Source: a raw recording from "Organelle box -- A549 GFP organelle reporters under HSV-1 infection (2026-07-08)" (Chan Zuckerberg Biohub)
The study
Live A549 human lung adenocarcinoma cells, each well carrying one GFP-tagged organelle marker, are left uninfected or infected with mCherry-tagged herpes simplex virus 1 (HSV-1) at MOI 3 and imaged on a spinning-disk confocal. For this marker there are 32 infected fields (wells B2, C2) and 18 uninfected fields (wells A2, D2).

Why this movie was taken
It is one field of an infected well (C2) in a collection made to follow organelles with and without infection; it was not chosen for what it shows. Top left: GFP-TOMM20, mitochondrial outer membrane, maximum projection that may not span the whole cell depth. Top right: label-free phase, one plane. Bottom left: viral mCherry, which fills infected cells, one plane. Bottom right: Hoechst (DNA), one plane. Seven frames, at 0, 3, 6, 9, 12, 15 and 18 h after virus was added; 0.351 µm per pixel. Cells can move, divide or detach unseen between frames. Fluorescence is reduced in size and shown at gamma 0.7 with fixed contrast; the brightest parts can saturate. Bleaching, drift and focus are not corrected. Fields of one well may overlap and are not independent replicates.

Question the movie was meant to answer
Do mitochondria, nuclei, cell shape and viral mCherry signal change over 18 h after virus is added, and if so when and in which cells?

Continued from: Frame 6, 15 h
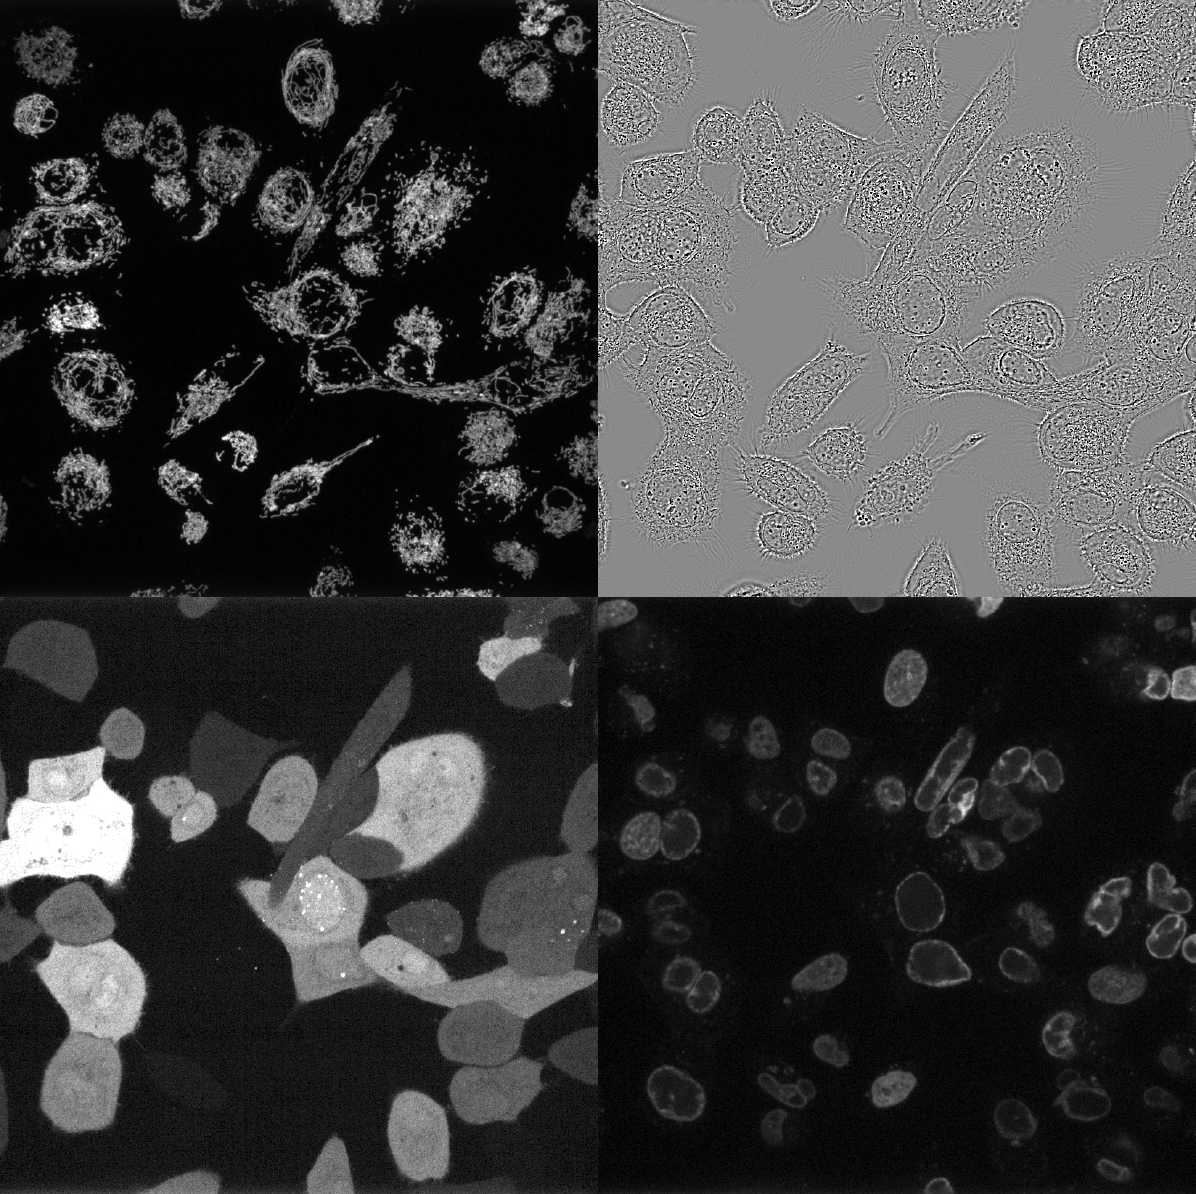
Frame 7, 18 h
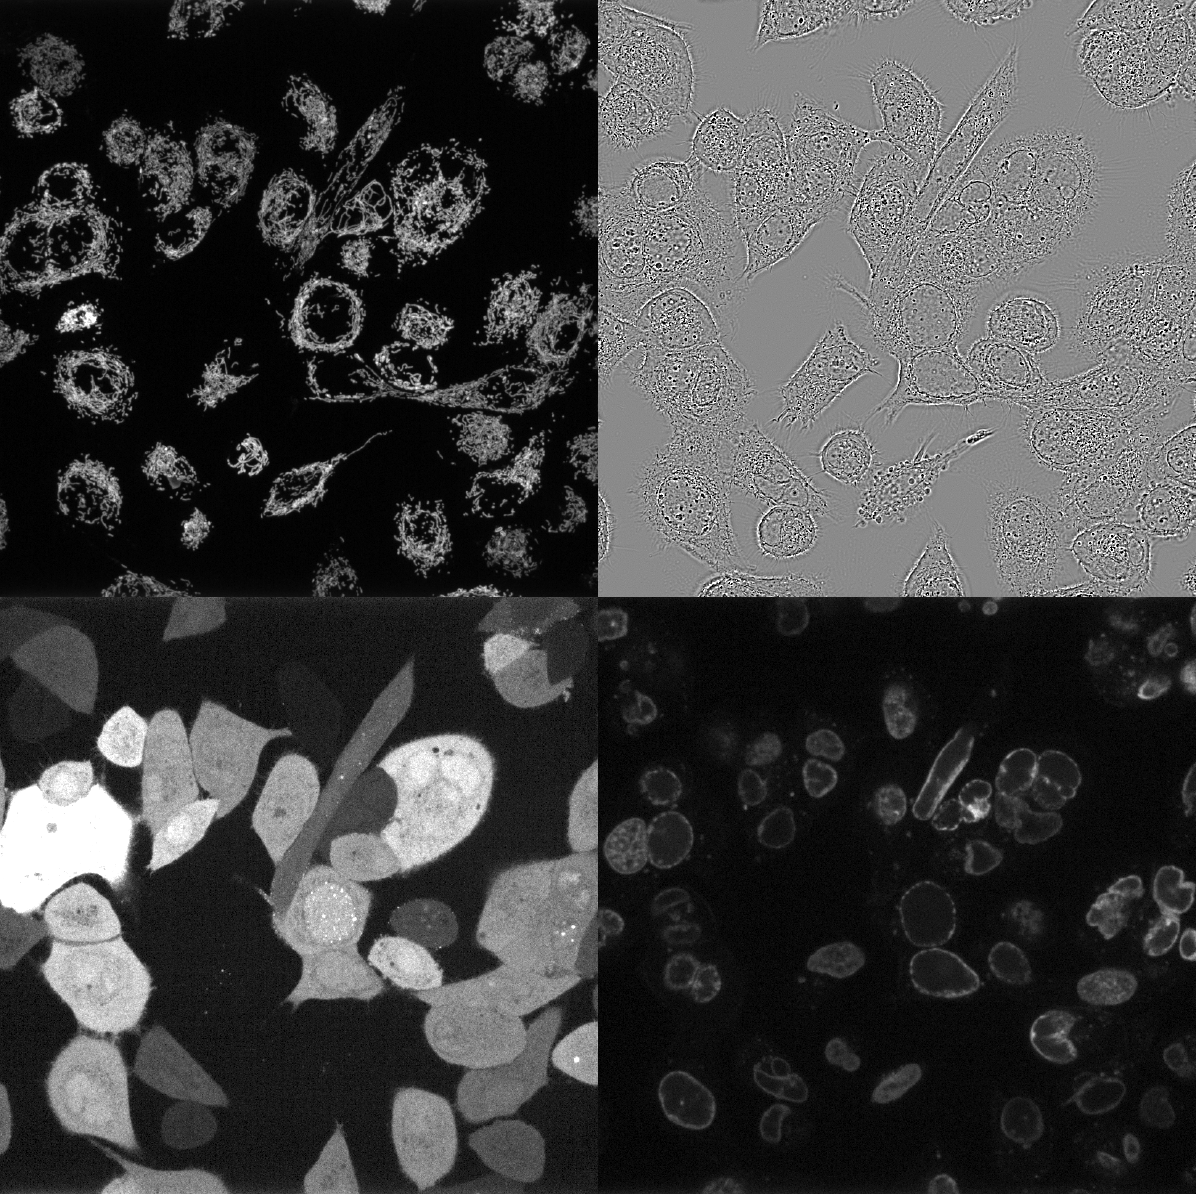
Viral expression is now almost field-wide. Early expressers have brightened (the brightest is saturated), and the cell near the top that was my dark comparison at 15 h now shows faint mCherry. Its wrapped mitochondrial tubules have collapsed into a crescent of shorter pieces, while its nucleus lacks a clear rim, so mitochondria may change early in some cells.

The elongated cell shows the opposite order: its nucleus is strongly rimmed and hollow, yet many of its mitochondria remain filamentous, though shorter than at 12 h. Nuclear remodelling and fragmentation are therefore not locked together.

In strong expressers, mitochondria are drawing in around enlarged, rimmed nuclei. The punctate cell has a tight ring around a nucleus that has grown since 9 h from roughly 200 to 350 µm² in cross-section. Perinuclear gathering is also reported in other HSV-1-infected cells (PMC11045090). The large expresser's rods also surround its nuclei, several of which share one mCherry-filled outline; two of the nuclear groups were in separate rounded cells at 6 h, so fusion is more likely than failed division, although overlap is possible. Retraction or microtubule-based transport probably drives the gathering.

A few cells around the central gap remain dark with unrimmed nuclei, though one is blebbing. No expresser has obviously lysed.

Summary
HSV-1 enters these lung epithelial cells, delivers DNA to nuclei and expresses its genes in waves. At 0–3 h the cells had no detectable mCherry, kept tubular mitochondria and still divided. Two or three cells expressed at 6 h, about a dozen at 9 h, roughly two dozen at 12 h and nearly the whole field by 18 h. Staggered first-round activation and later spread cannot be separated.

From 9 h, expressing nuclei acquired dim interiors and Hoechst rims, and several enlarged. This fits replication compartments pushing chromatin outward and later nuclear swelling (PMC6832731), though no compartment was labelled.

Mitochondria changed in two phases. Up to 9 h they gathered inward and free short pieces became scarcer; from 12 h many expressers exchanged tubules for short rods, suggesting a shift toward fission or away from fusion. By 18 h, mitochondria of several strong expressers surrounded enlarged nuclei; retraction or microtubule transport could have gathered them. In other cells HSV-1 also first elongates and gathers mitochondria, with fragmentation late (PMC11045090).

Cells retracted from 3–6 h, partly before detectable mCherry, and gaps grew from 5% to about 20% of the field. Most expressers stayed attached, with no obvious lysis.

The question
Yes, all four features change. mCherry appears at 6 h and rises through 18 h. Nuclear rims accompany expression from 9 h and are clearest at 15–18 h. Free short mitochondrial pieces fall from 3.7% to 2.5% of mitochondrial area by 9 h, then double to about 5% at 15–18 h, unevenly between cells. Shape changes begin early, including in cells still dark; two such cells, the granular one with the mitochondrial ring and the elongated one, later expressed.

Two uninfected fields show no mCherry, no widespread hollow nuclei and no comparable mitochondrial fall and rise; their gaps close almost completely, and mitoses are still seen at 12 or 18 h. Two other infected fields repeat the mitochondrial fall and rise. The link to infection is therefore strong at field level, but weaker cell by cell: dark cells may be infected, uninfected cells also carry short mitochondria, and three-hour gaps blur order and identity.

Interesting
1. In the brightest left cell, one mCherry outline holds two nuclei from 9 to 18 h, one rimmed and one textured. At 6 h the textured nucleus probably lay in a dark neighbour, so the cells may have fused, leaving nuclei at different viral stages in shared cytoplasm. Moderately sure; overlap could mislead, and fusion is usually rare in HSV-1 infection (PMC5962101). Test with a membrane marker, z-stacks and ICP8 staining.

2. Nuclear change and mitochondrial fragmentation uncouple: the elongated expresser is strongly rimmed yet still partly filamentous at 18 h, while the faint expresser near the top has shorter mitochondria without a clear rim. Separate triggers are possible. Fairly sure of the pattern, unsure of the cause. Test by blocking viral DNA polymerase or Drp1, tracking cells at shorter intervals.

3. One expresser accumulates mCherry puncta inside its nuclear outline from 9 h, more numerous and brighter by 12 h. Reporter aggregates or capsid assembly sites could explain them; badly tagged capsid protein aggregates in nuclei in other work (PMC3432071), but this reporter's fusion partner, if any, is unknown. Sure of the puncta, unsure of identity. Test with capsid-protein and ICP8 staining, or correlative electron microscopy.

